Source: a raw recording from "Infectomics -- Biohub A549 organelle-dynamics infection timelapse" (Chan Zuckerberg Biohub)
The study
Live A549 human lung adenocarcinoma cells carrying fluorescent reporters are filmed in 3D on Mantis, a combined label-free and light-sheet microscope. With this marker, 81 fields were filmed in each of three conditions: uninfected, dengue virus (MOI 5) and Zika virus (MOI 5).

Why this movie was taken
It is one of the 81 dengue fields, all from well B3, in a systematic collection; it was not chosen for what it shows and may be uneventful. Left panel: fluorescence, green = CAAX-mScarlet (plasma membrane), magenta = H2B-IFP (nucleus). Right panel: label-free phase of the same field, one plane. No channel reports which cells are infected. There are 11 frames, 120 min apart, from 5 h to 25 h after infection (taking the archive's 'hours post perturbation' as the first frame); 0.260 µm per pixel. Fluorescence is a projection that may not span the cells' whole depth, reduced in size, at gamma 0.7 and fixed contrast; the brightest parts can saturate. Bleaching, drift and focus are not corrected. Fields of one well can overlap, so they are not independent replicates.

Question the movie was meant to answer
How, if at all, do the membrane, nuclei and label-free appearance of cells in a dengue-exposed well change over these hours, compared with uninfected and Zika wells?

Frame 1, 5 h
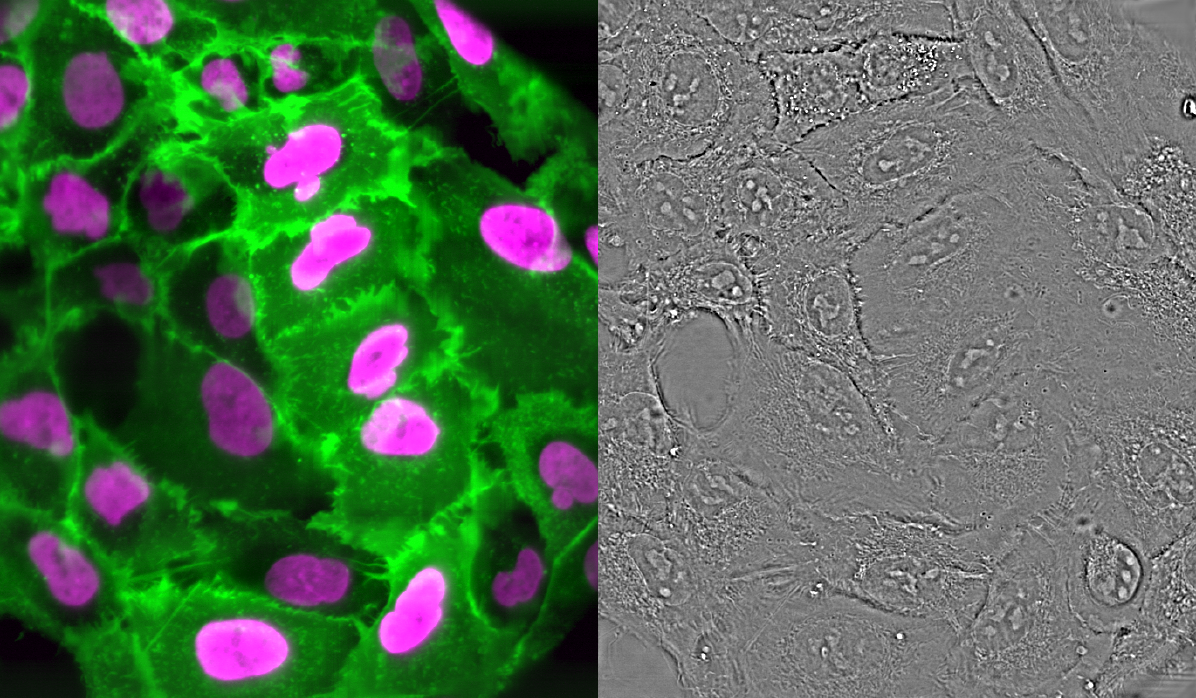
These are A549 cells, an epithelial line from a human lung adenocarcinoma. CAAX-mScarlet is anchored by its lipid tail to the inner face of the plasma membrane, and H2B-IFP is built into chromatin. Dengue normally enters by endocytosis, releases its RNA from acidified endosomes and replicates on remodelled ER, so neither marker reports infection directly. The test is whether replication and the host's response eventually alter cell shape, adhesion, chromatin or survival.

At 5 h the cells form a spread, nearly confluent sheet with a few gaps, including an oval one that neighbouring cells curve around. CAAX is strongest where edges ruffle, overlap or extend fine spikes, which suggests active, adherent borders. Nuclei are in interphase, with prominent nucleoli in phase. H2B level differs greatly between cells, probably through reporter expression. Several nuclei are lobed and two carry an attached bud: a very H2B-bright one, with a small H2B body on its other side, and one at the right. Such irregularity is common in this aneuploid cancer line, so it is weak evidence for infection.

A few cells are rich in granules, and one near the lower right looks compact and round in phase around an indented nucleus, perhaps stressed or lying over its neighbours. In other work on A549 cells, dengue-induced death became prominent only at 48 h (PMC3817122), so I take this frame as the baseline.

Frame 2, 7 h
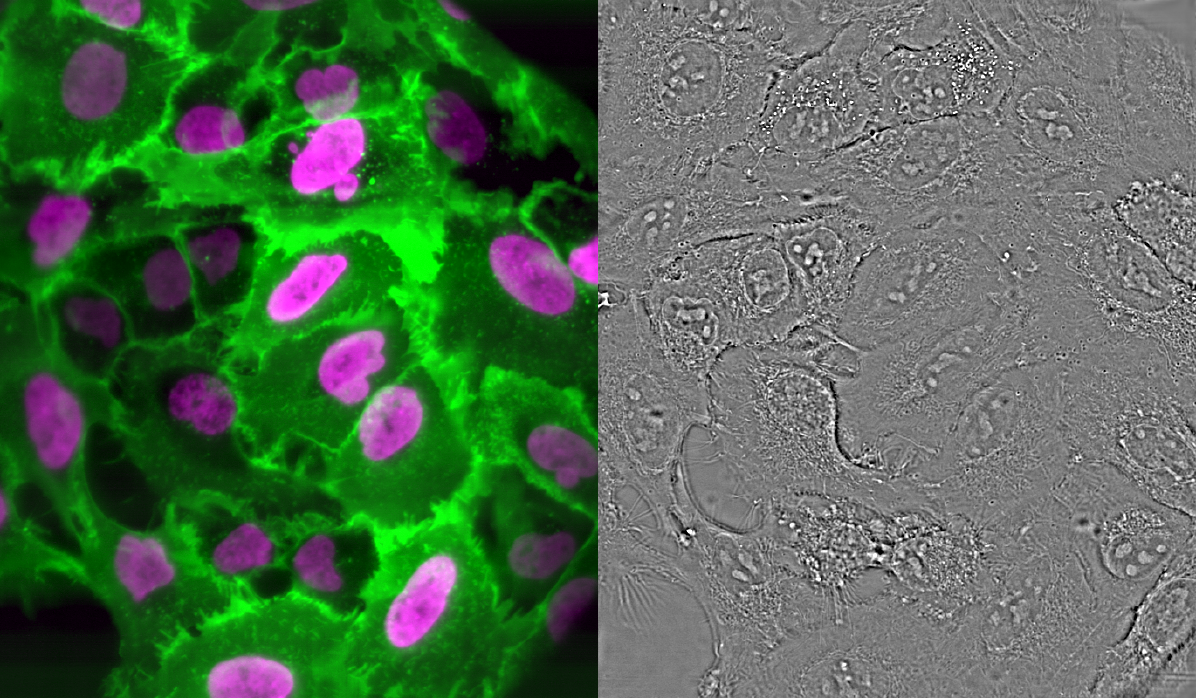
The sheet is remodelling by migration and growing, with no clear sign of dengue damage. Near the bottom, where one spread cell held a single nucleus at 5 h, two smaller nuclei now sit in granular neighbouring cells with a bright contact between them. Each carries a little under half of the earlier nucleus's H2B, which strongly favours a recent division, although mitosis itself fell between frames.

The oval gap has shifted and been reshaped as its bordering cells crawled, while bare substrate has widened at the lower left. The cell above the gap has pulled in: its nucleus is smaller in outline and its border stands out in phase. Its chromatin is also the most mottled among the nuclei lying wholly in view and its nucleoli are hard to see, so it is probably condensing its chromosomes to divide, not just spreading less. CAAX has intensified between two central cells, probably where their lamellae overlap or fold.

The brightest budded nucleus keeps its bud and the small H2B body on its other side. The body resembles a micronucleus or attached bleb and need not be viral. The compact lower-right cell now looks flatter, which weakens my suggestion that it was stressed.

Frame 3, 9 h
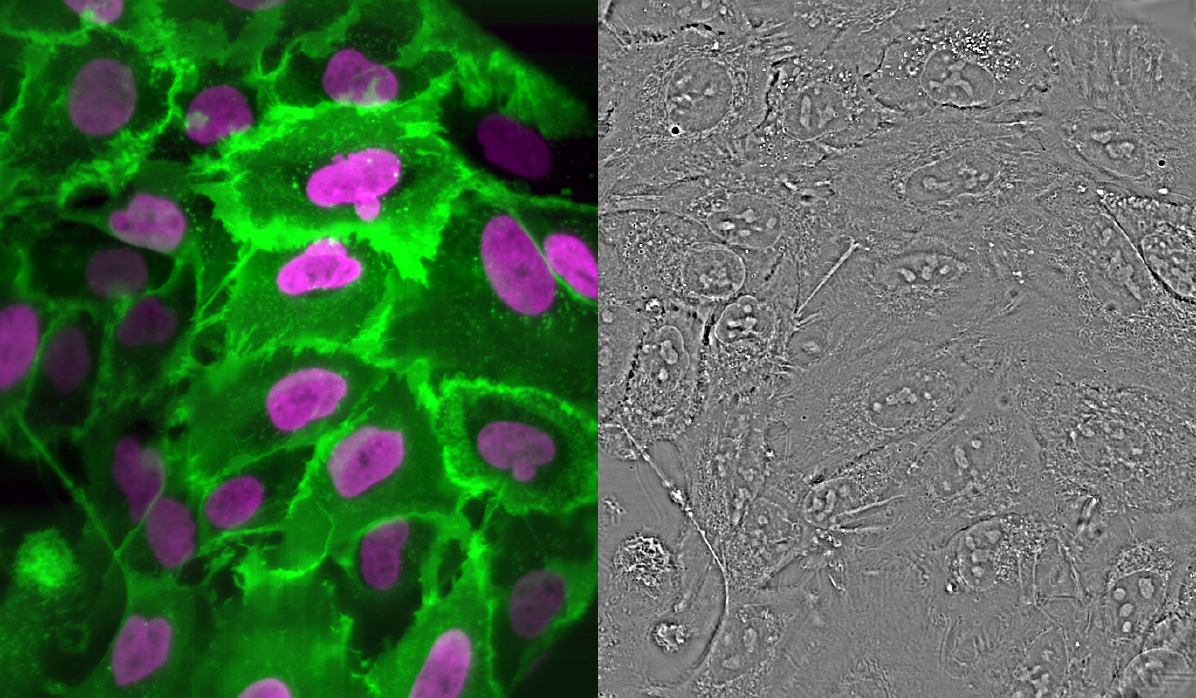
The sheet is still rearranging, and a second division has probably occurred. Where the contracted cell above the gap held one mottled nucleus at 7 h, two similar, fairly dim nuclei now lie close together slightly lower, with smooth interphase chromatin. Division within two hours fits the mottled chromatin seen before, although migration could also have brought nuclei together.

The oval gap has closed as neighbouring cells moved in. The suspected earlier daughters have separated and spread. At the lower left, cells have pulled apart but remain joined by a thin, beaded CAAX-positive strand, probably a tether or retraction fibre drawn out during migration.

Two granular bodies now lie on the bare area there; the larger carries CAAX but shows no clear H2B, suggesting cell fragments or debris, possibly from a death elsewhere. The nuclear bud persists, while its separate H2B body is no longer evident. None of this singles out dengue.

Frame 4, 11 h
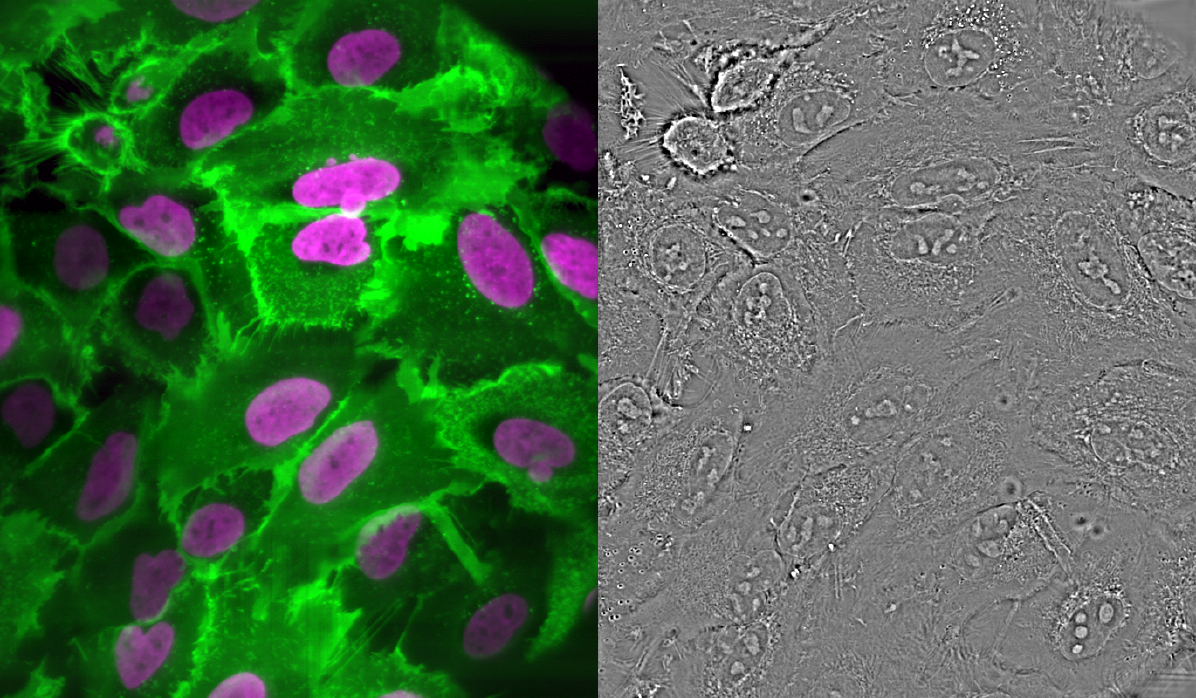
A third division has probably just finished, so the dengue-exposed sheet is still proliferating. At the upper left, the spread cell with one large nucleus at 9 h has been replaced by two adjacent compact cells, each with a small nucleus. Retraction fibres fan out from them, marking where the rounding mother probably stayed attached to the substrate. The matched pair makes division likelier than virus-induced rounding, and respreading by the next frame would support that.

The suspected daughters of the second division have moved apart and flattened, strengthening that reading. Cells have spread over the bare lower-left area; the beaded tether and granular bodies there are no longer evident.

The two cells brightest in H2B have drawn together, with an intense spot where the upper nucleus's bud was. The bud is probably pressed against the CAAX-rich membrane between them. A chromatin bridge between sisters is unlikely, because these were separate, spread cells from 5 to 9 h, their nuclei more than 20 µm apart. The other budded nucleus, at the right, is unchanged. I see no widespread damage.

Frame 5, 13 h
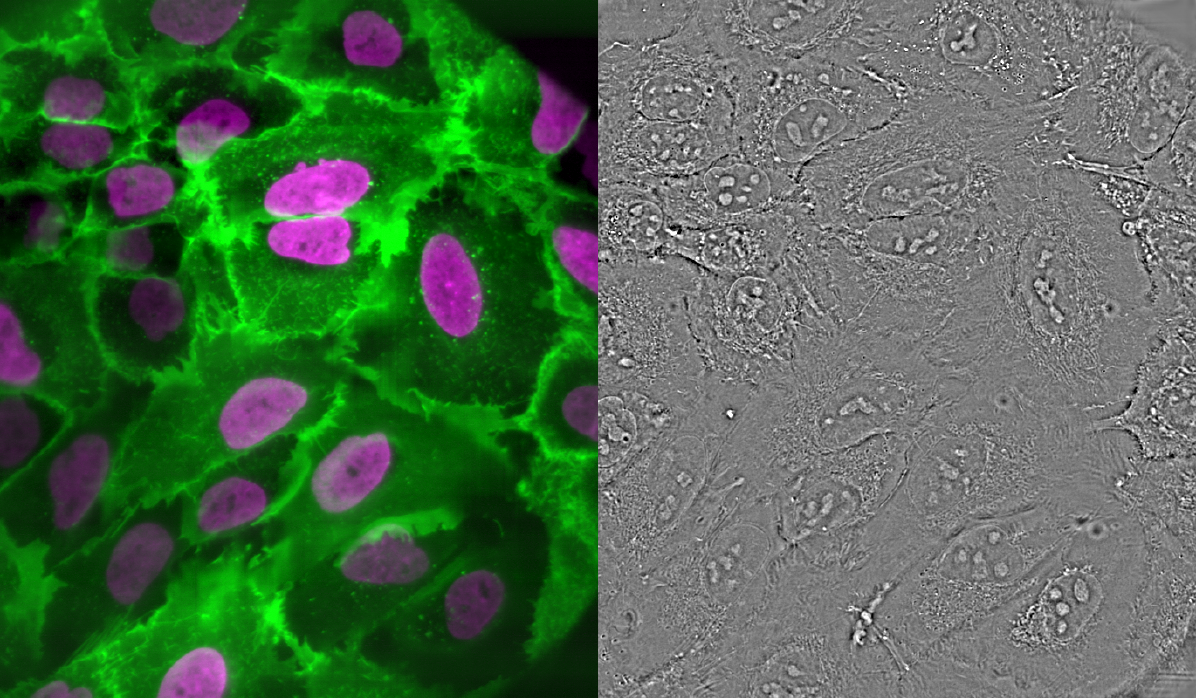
The sheet is still dividing and migrating, and the compact upper-left pair has respread as predicted. Two matched interphase nuclei now face each other across a straight CAAX-rich junction, and the retraction fibres have gone, which strongly favours division over virus-induced rounding.

A fourth division has probably occurred just below: one dim nucleus at 11 h seems to have given way to two smaller ones in compact, granular cells. Together they carry about as much H2B as the single nucleus did, as daughters should, although mitosis again fell between frames.

A continuous CAAX line now separates the two H2B-brightest nuclei, confirming that they belong to separate cells, and the bright spot between them has gone. The upper nucleus's bud now seems to overlap its nucleus, and small blebs on the far side persist.

At the right, the cell with the other budded nucleus has probably retreated, leaving short fibres at its edge while its large neighbour spread over the space. This looks like exchange of territory, not detachment, and nothing yet points to dengue damage.

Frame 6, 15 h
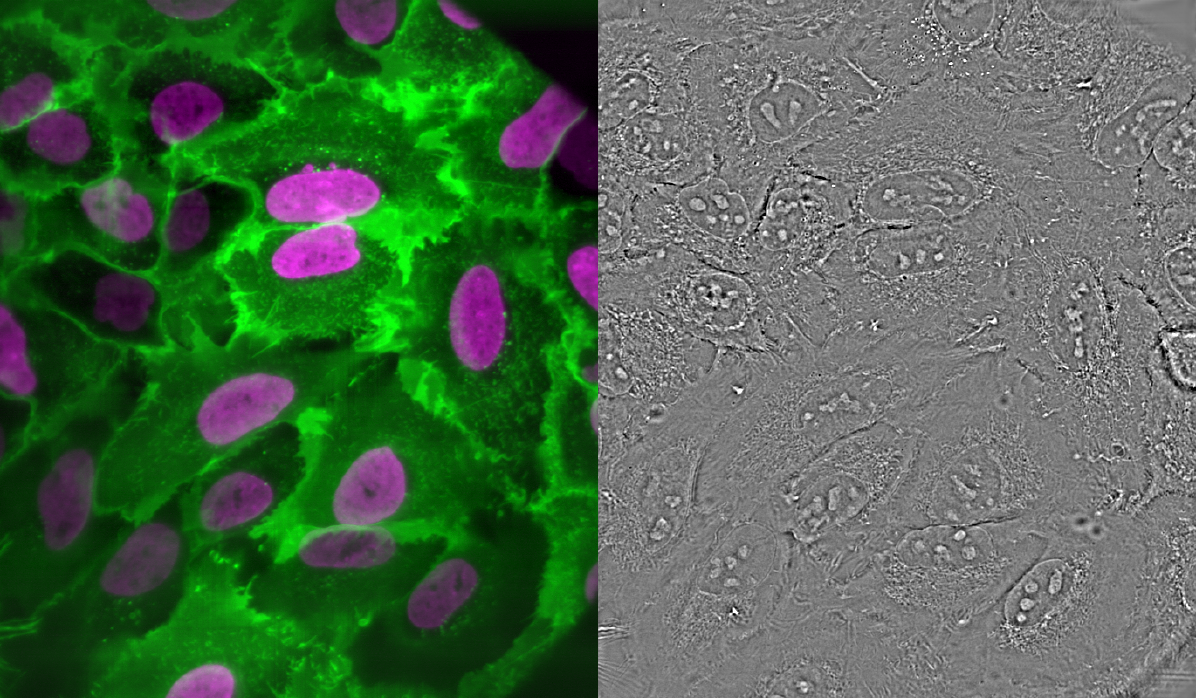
The sheet is rearranging without an obvious new mitosis or death, so dengue exposure has not produced visible collapse by 15 h. The two H2B-brightest cells remain in contact. The lower one's boundary has become more serrated, while CAAX has broadened beside their junction, probably because ruffling lamellae overlap there. The small H2B blebs on the upper nucleus persist beside its CAAX-positive puncta, probably endosomal or Golgi-derived membrane. Its large bud is still not distinct and its outline is smoother than at 5 to 9 h, so the irregularity varies and is not progressing toward fragmentation.

The small, dim cells to their left have changed places: one seems to have squeezed in beside the bright pair, fitting migration after the suspected fourth division. The third division's daughters have separated further.

Lower down, two neighbouring nuclei have been brought edge to edge, and the lower one is now narrower, probably deformed by crowding. A thick-edged cell at the right border may be rounding, but it is too cropped to call mitotic or infected.

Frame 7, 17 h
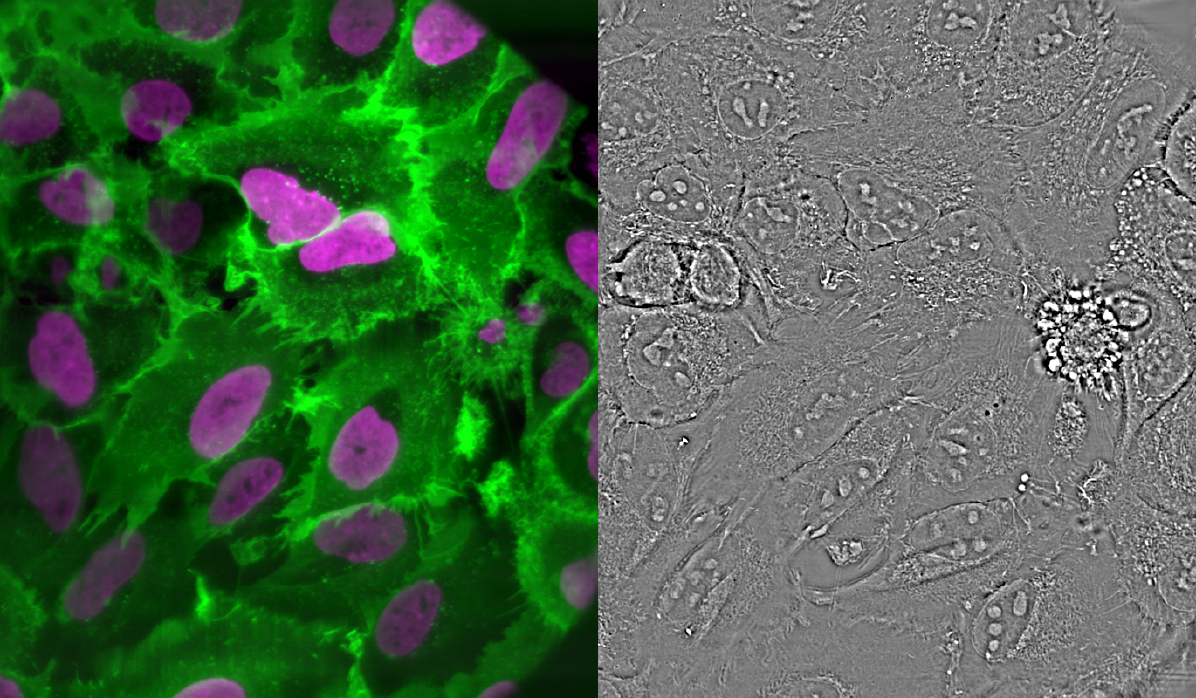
One cell in the sheet has probably died by apoptosis, the first clear death in this field. Right of the H2B-brightest pair, a spread cell with a smooth oval nucleus at 15 h has given way to a contracted, heavily blebbed cell with only small, separate H2B bodies. Fine CAAX-positive fibres radiate from it, probably marking former attachments. Caspase-driven cortical contraction and nuclear fragmentation would explain this; the dense blebs and uneven H2B make division less likely. The thick-edged border cell moving in is another possible source. Dengue can trigger apoptosis in other work, but one death cannot be assigned to it here.

Meanwhile, the sheet is still proliferating. At the left, two compact, thick-edged cells with small, dim H2B bodies now sit where one lobed nucleus was, probably a fifth division; respreading would support that. The bright pair has rotated, and the upper nucleus keeps its small blebs. Neighbours show no spreading collapse.

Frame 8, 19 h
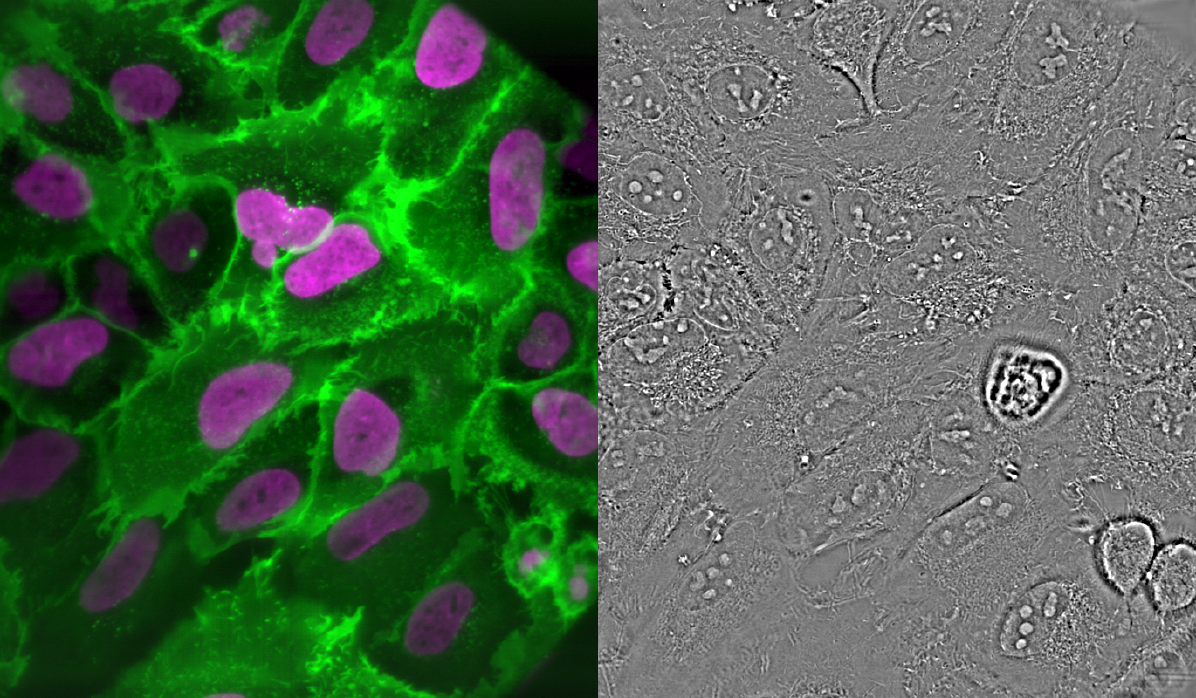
The sheet is closing over its dead cell while still dividing. The blebbed cell has condensed into a compact, refractile body, and almost no H2B or CAAX signal remains beneath it, where neighbours now form a continuous layer. It has probably been extruded above the imaged fluorescence depth, which supports apoptosis over division.

The compact left pair has flattened around two dim interphase nuclei with a CAAX-positive border between them, supporting the fifth division. A sixth has probably just occurred at the lower right, where two rounded cells, each with a small H2B mass, sit side by side; respreading would test this.

The upper of the two H2B-brightest nuclei is now deeply notched and has a distinct bud again, returning to about the irregularity it had at 5 to 9 h after a smoother spell. CAAX puncta cluster in the notch, perhaps where centrosomal or Golgi-associated forces indent a weak envelope. Its chromatin is not condensed, so this is not apoptosis, and nothing ties it to dengue.

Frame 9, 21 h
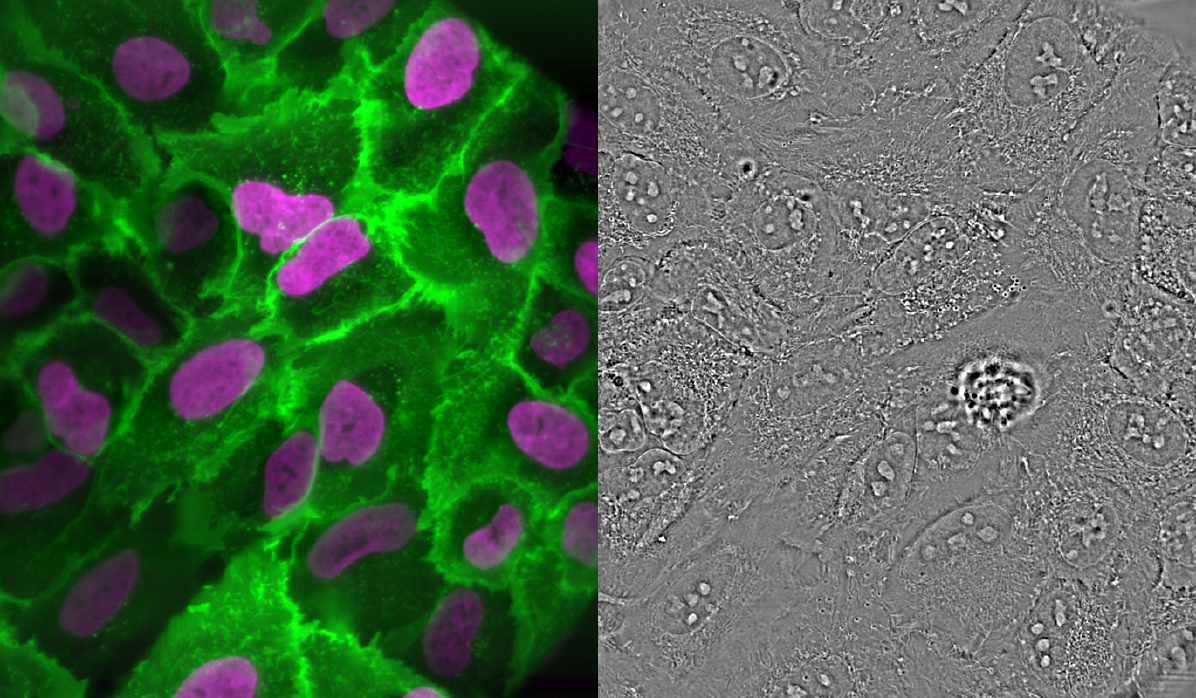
The sixth division is now well supported, and the dengue-exposed sheet is still incorporating new cells at 21 h. The two rounded cells at the lower right have flattened, and each has an interphase nucleus. The fully visible daughter has an indented nucleus within a broad, CAAX-rich skirt, probably where its spreading lamella ruffles over its neighbours.

The dead cell's remnant persists above the sheet as a coarser, dark-grained body with no clear H2B beneath it. It has probably broken down further without being shed, while the surviving cells below remain spread.

The upper of the two H2B-brightest nuclei has a shallower notch and no distinct bud, so its deformation at 19 h was at least partly reversible, as mechanical indentation would allow. Two other nuclei now press against one CAAX-lined border, and the elongated nucleus below has bent, probably through crowding. I see no new death or dengue-specific change.

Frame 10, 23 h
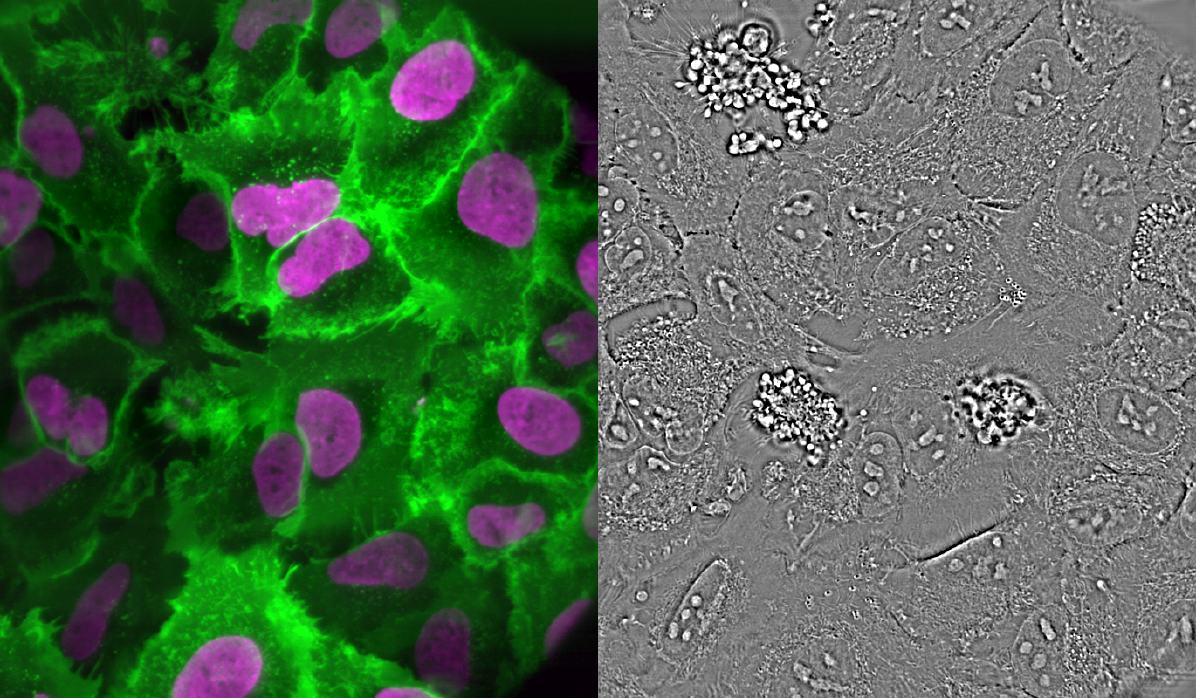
Two more cells have died within two hours, probably by apoptosis, making this the first interval with several deaths. At the upper left and left of centre, spread cells with smooth oval nuclei at 21 h have become clusters of refractile blebs, leaving only small or faint H2B remnants. Retraction fibres radiate at the upper-left site and ragged CAAX-positive membrane remains at the other, as expected if caspase-driven contraction tore the cells from their attachments. Most of each blebbed body probably lies above the imaged fluorescence depth. Neither cell looked abnormal at 21 h, so collapse was rapid once it began.

Neighbours have not yet fully sealed the dark gaps, but they remain spread, and the older remnant still sits over intact cells. The bent nucleus below has straightened into a teardrop, supporting reversible crowding.

Three deaths since 17 h would fit late dengue-induced apoptosis, but background death in a crowded culture or phototoxicity could also explain them; uninfected fields are needed.

